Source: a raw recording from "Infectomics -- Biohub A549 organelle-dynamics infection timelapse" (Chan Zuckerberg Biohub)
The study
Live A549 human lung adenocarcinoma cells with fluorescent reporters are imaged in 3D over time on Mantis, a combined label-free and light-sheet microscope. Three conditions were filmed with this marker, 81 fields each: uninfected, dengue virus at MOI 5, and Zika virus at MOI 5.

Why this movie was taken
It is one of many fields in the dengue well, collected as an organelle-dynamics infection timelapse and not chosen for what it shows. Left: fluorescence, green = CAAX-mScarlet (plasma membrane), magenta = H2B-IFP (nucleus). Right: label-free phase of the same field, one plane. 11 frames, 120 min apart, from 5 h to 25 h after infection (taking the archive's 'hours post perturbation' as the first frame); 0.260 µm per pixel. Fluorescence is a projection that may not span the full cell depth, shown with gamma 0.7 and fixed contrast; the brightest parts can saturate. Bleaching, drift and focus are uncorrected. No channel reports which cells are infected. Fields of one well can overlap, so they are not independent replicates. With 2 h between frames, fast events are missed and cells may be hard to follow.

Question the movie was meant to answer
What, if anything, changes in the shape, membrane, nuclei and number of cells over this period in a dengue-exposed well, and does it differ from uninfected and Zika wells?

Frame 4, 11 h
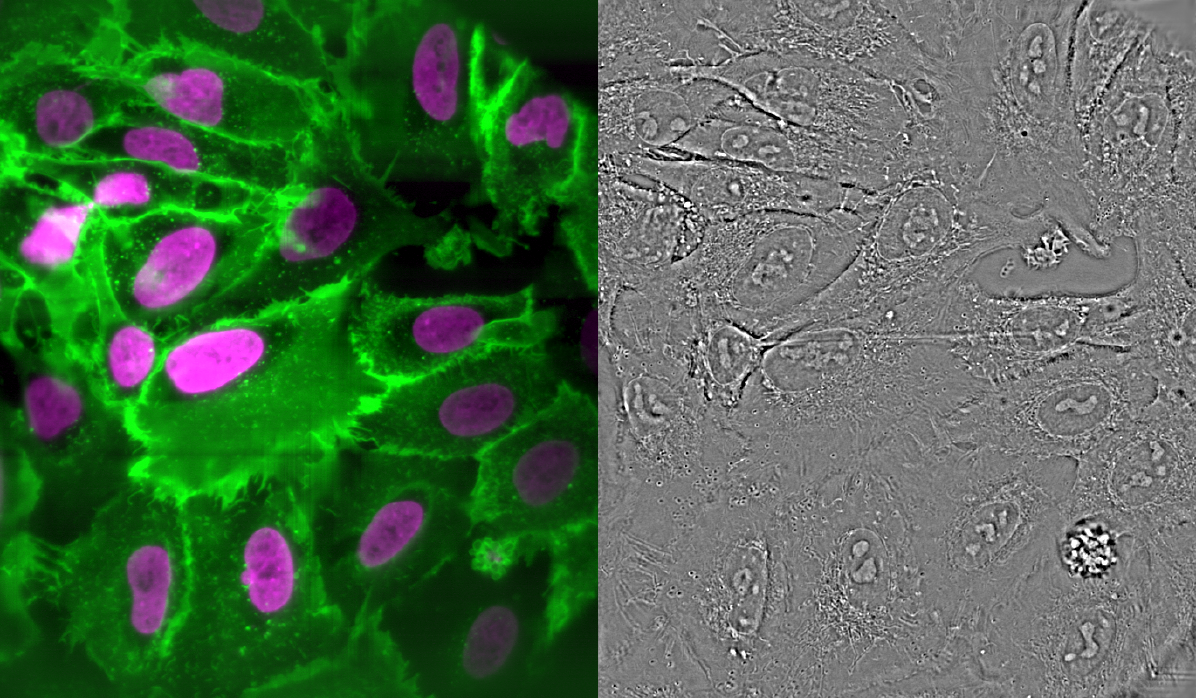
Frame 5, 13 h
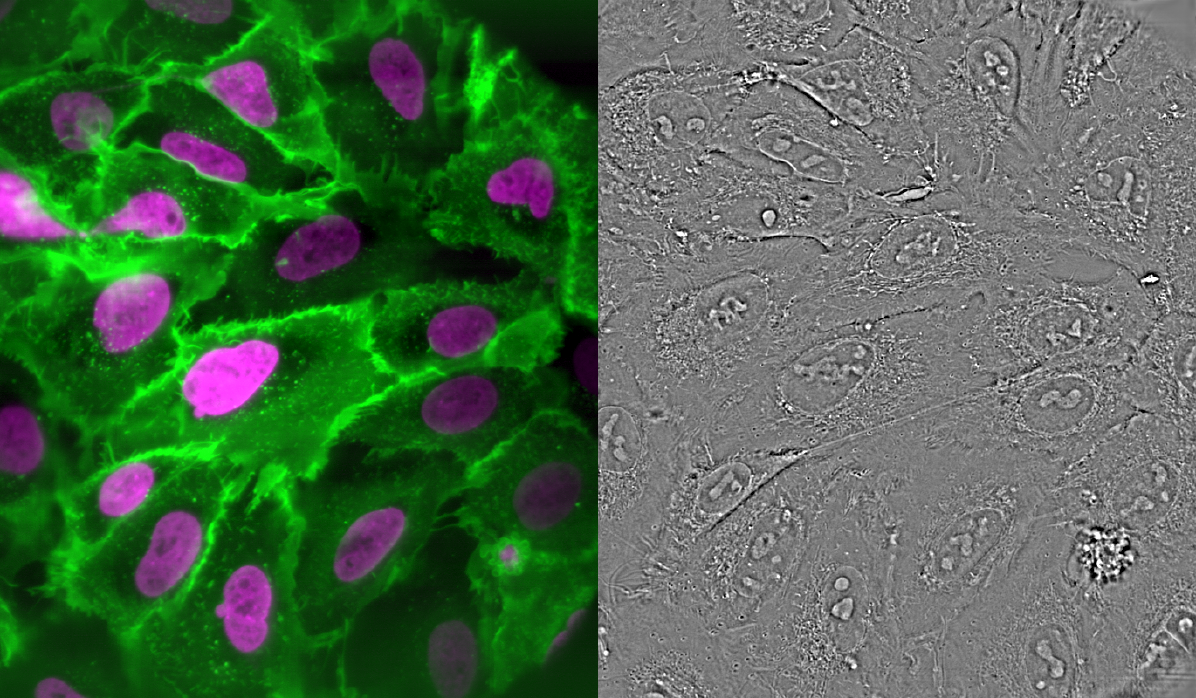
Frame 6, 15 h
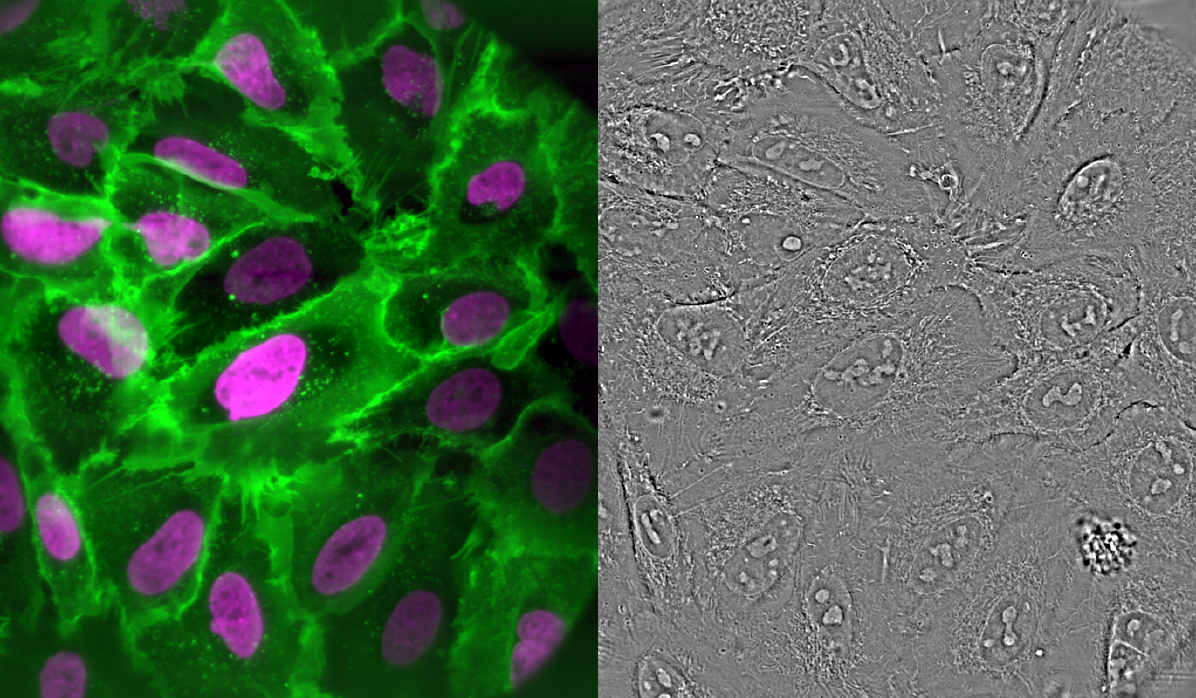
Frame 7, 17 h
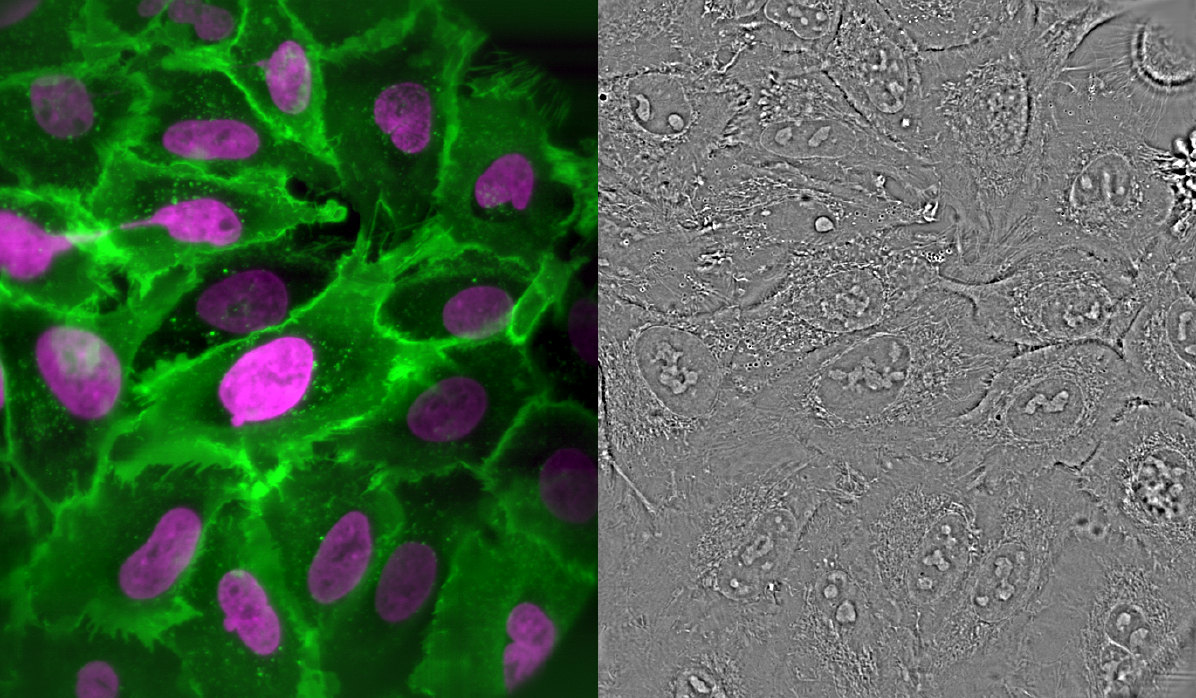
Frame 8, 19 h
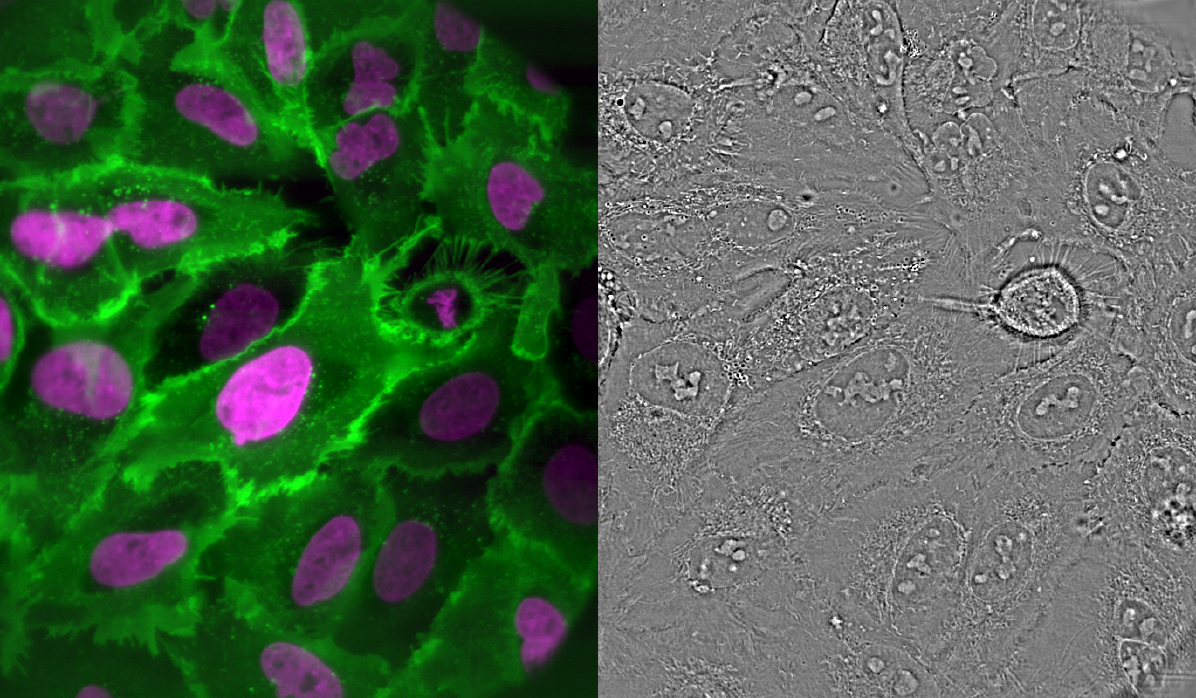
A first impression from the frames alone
A drawn-out chromatin link apparently refills into a broad neck, with late merging of the sister cells. Seen: two nuclei taper toward one membrane-rich contact at 13 h. Their link thins almost to background at 17 h with the nuclei over 40 µm apart. By 19 h they are about 25 µm apart, a broad H2B neck joins them and the dense contact is gone. Known: unresolved chromatin bridges can delay abscission and lead to binucleation. Inference: the link was never fully cut, and chromatin or nuclear lobes flowed back when traction eased, so cytokinesis regressed about 8 h after the sisters first appeared. The unusual part is the reversal after extreme stretching, because stretched bridges are usually expected to break or be cut. Two-hour sampling and projection leave re-collision of severed sisters possible.

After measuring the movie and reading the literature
Bridged sister cells rejoin, then apparently die
In one cell pair out of one seen to do this, two nuclei joined by a thin DNA link were pulled about 41 µm apart, came back under what looks like a single cell outline within four hours, and had probably died by the next frame.

This is one pair in one of six movies, and the decisive tests (z-stacks, a midbody or envelope marker, faster sampling) could not be run. What follows separates what is seen from what is inferred.

Seen. Two connected nuclei appear at 11 h in the upper left, near where one interphase nucleus lay at 9 h. They taper toward a CAAX-rich contact and move from 20.5 to 41.3 µm apart by 17 h. Their H2B link falls to 0.020 at 15 h and 0.030 at 17 h, where background is 0.009-0.018. At 19 h they are 24.9 µm apart with a neck 6.5 µm wide, and at 21 h 18.4 µm apart. The dense contact has largely gone at 19 h, although a membrane line still meets the neck; by 21 h it is absent and one outline surrounds both nuclei. At 23 h the pair is gone and a rounded, blebbed body with H2B fragments lies in its place.

Inferred. Late regression of cytokinesis in a bridged sister pair is the best account (about 65%). Tails that lengthened and stayed aligned between 15 and 17 h suggest tension still crossed the junction. Against this, the junction is almost at background, and the severed Zika pair also kept a tail for hours. Severed sisters sliding over one another remain a serious rival: at 21 h a cleft and bright seam divide the nuclei, and their projected area shrinks from 638 to 508 µm². Projection could therefore have produced the apparent broad neck and joining, though not the separation and return. 'Chromatin flowed back' and 'never fully cut' are unproven. The sister relation is also inferred: no mitotic figure was caught, and summed H2B rises from 2888 to 3935, with saturation. Death of this pair is judged by position alone. Its cause and any dengue link are untested.

Elsewhere, 0 of 5 other movies show a return. The one other clear bridged pair, in a Zika field, was severed by 13 h. The detector misses many frames of the known case, so absence elsewhere is weak evidence.

Both fates are known. The nearest paper opened, a review of the abscission checkpoint, lists resolution, breakage and furrow regression after hours of delay; another states regression or rupture. Re-fusion of tethered sisters is described in Hodgkin cells. The record has no paper. What is left as new is one time course of wide stretching, return and probable death: an illustrative case, not a new phenomenon.

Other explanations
1. Severed sisters slid back and overlap, both membranes complete (about 20%). For: near-background junction at 15-17 h, membrane line at 19 h, bright seam, cleft and shrinking projected area at 21 h. Against: no CAAX line between nuclei at 21 h although nearby borders are bright, and a single outline; the projection may not span full depth, so this is not decisive.
2. Abscission completed, then sister or virus-driven fusion (about 8%). Not separable from regression at 2 h sampling; no infection marker.
3. One undivided cell with a squeezed nucleus (about 5%). Against: separate territories with membrane between at 13-17 h. For: no mitotic figure caught.
4. Wholly display artefact (about 2%). Against: consistent shapes over six frames in two channels.
Death: the 23 h body could be a neighbour while the pair left the field; no similar bright pair remains nearby. Death of the pair about 80%, by position only. A dengue link is not testable (1 cell).

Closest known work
Nearest: PMC8699595 (opened; review). Unresolved chromatin bridges delay abscission for hours and then end in resolution, breakage or cleavage-furrow regression; breakage correlates with bridge extension. Same: bridge, hours of delay, both fates. Different: the retrieved passages follow no single pair through wide separation and return.
PMC12217976 (opened): unresolvable bridge gives regression with binucleated progeny, or rupture. Different: BLM loss and replication stress.
PMC12528419 (opened): bridged nuclei are under tension, which furrow regression would likely diminish. Different: focuses on preventing breakage.
PMC4718638 (opened): bridges rarely break in anaphase and persist to delay abscission or cause regression.
PMC2851613 (opened): HeLa H2B-GFP time-lapse with bridges; a small cell fused with a sister or died. Different: micronuclei, drug-induced.
PMC5432067 (opened): cites Rengstl 2013 (not opened) for re-fusion of tethered sisters in Hodgkin cells; retrieved passages mention no chromatin bridge.
PMC4936369 (abstract only): Salmonella blocks host cytokinesis.
Left as new: only one illustrative time course (stretch to 41 µm, return within 2-4 h, probable death). No new mechanism.

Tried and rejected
A first dumbbell detector missed the known pair at 13 h, so its negatives were discarded. A second found the main pair at 13 h, one tail at 17 h and the Zika bridge, but missed the main pair at 15 h and the broad necks, and gave several false tails. Its 'link' in dengue other3 at 5 h is two adjacent nuclei without a convincing thread.
Integrated H2B as proof of mitosis was rejected: it rises from 2888 to 3935, the signal saturates, and the projection type and bleaching are unknown.
A virus-specific cause was rejected as untestable.

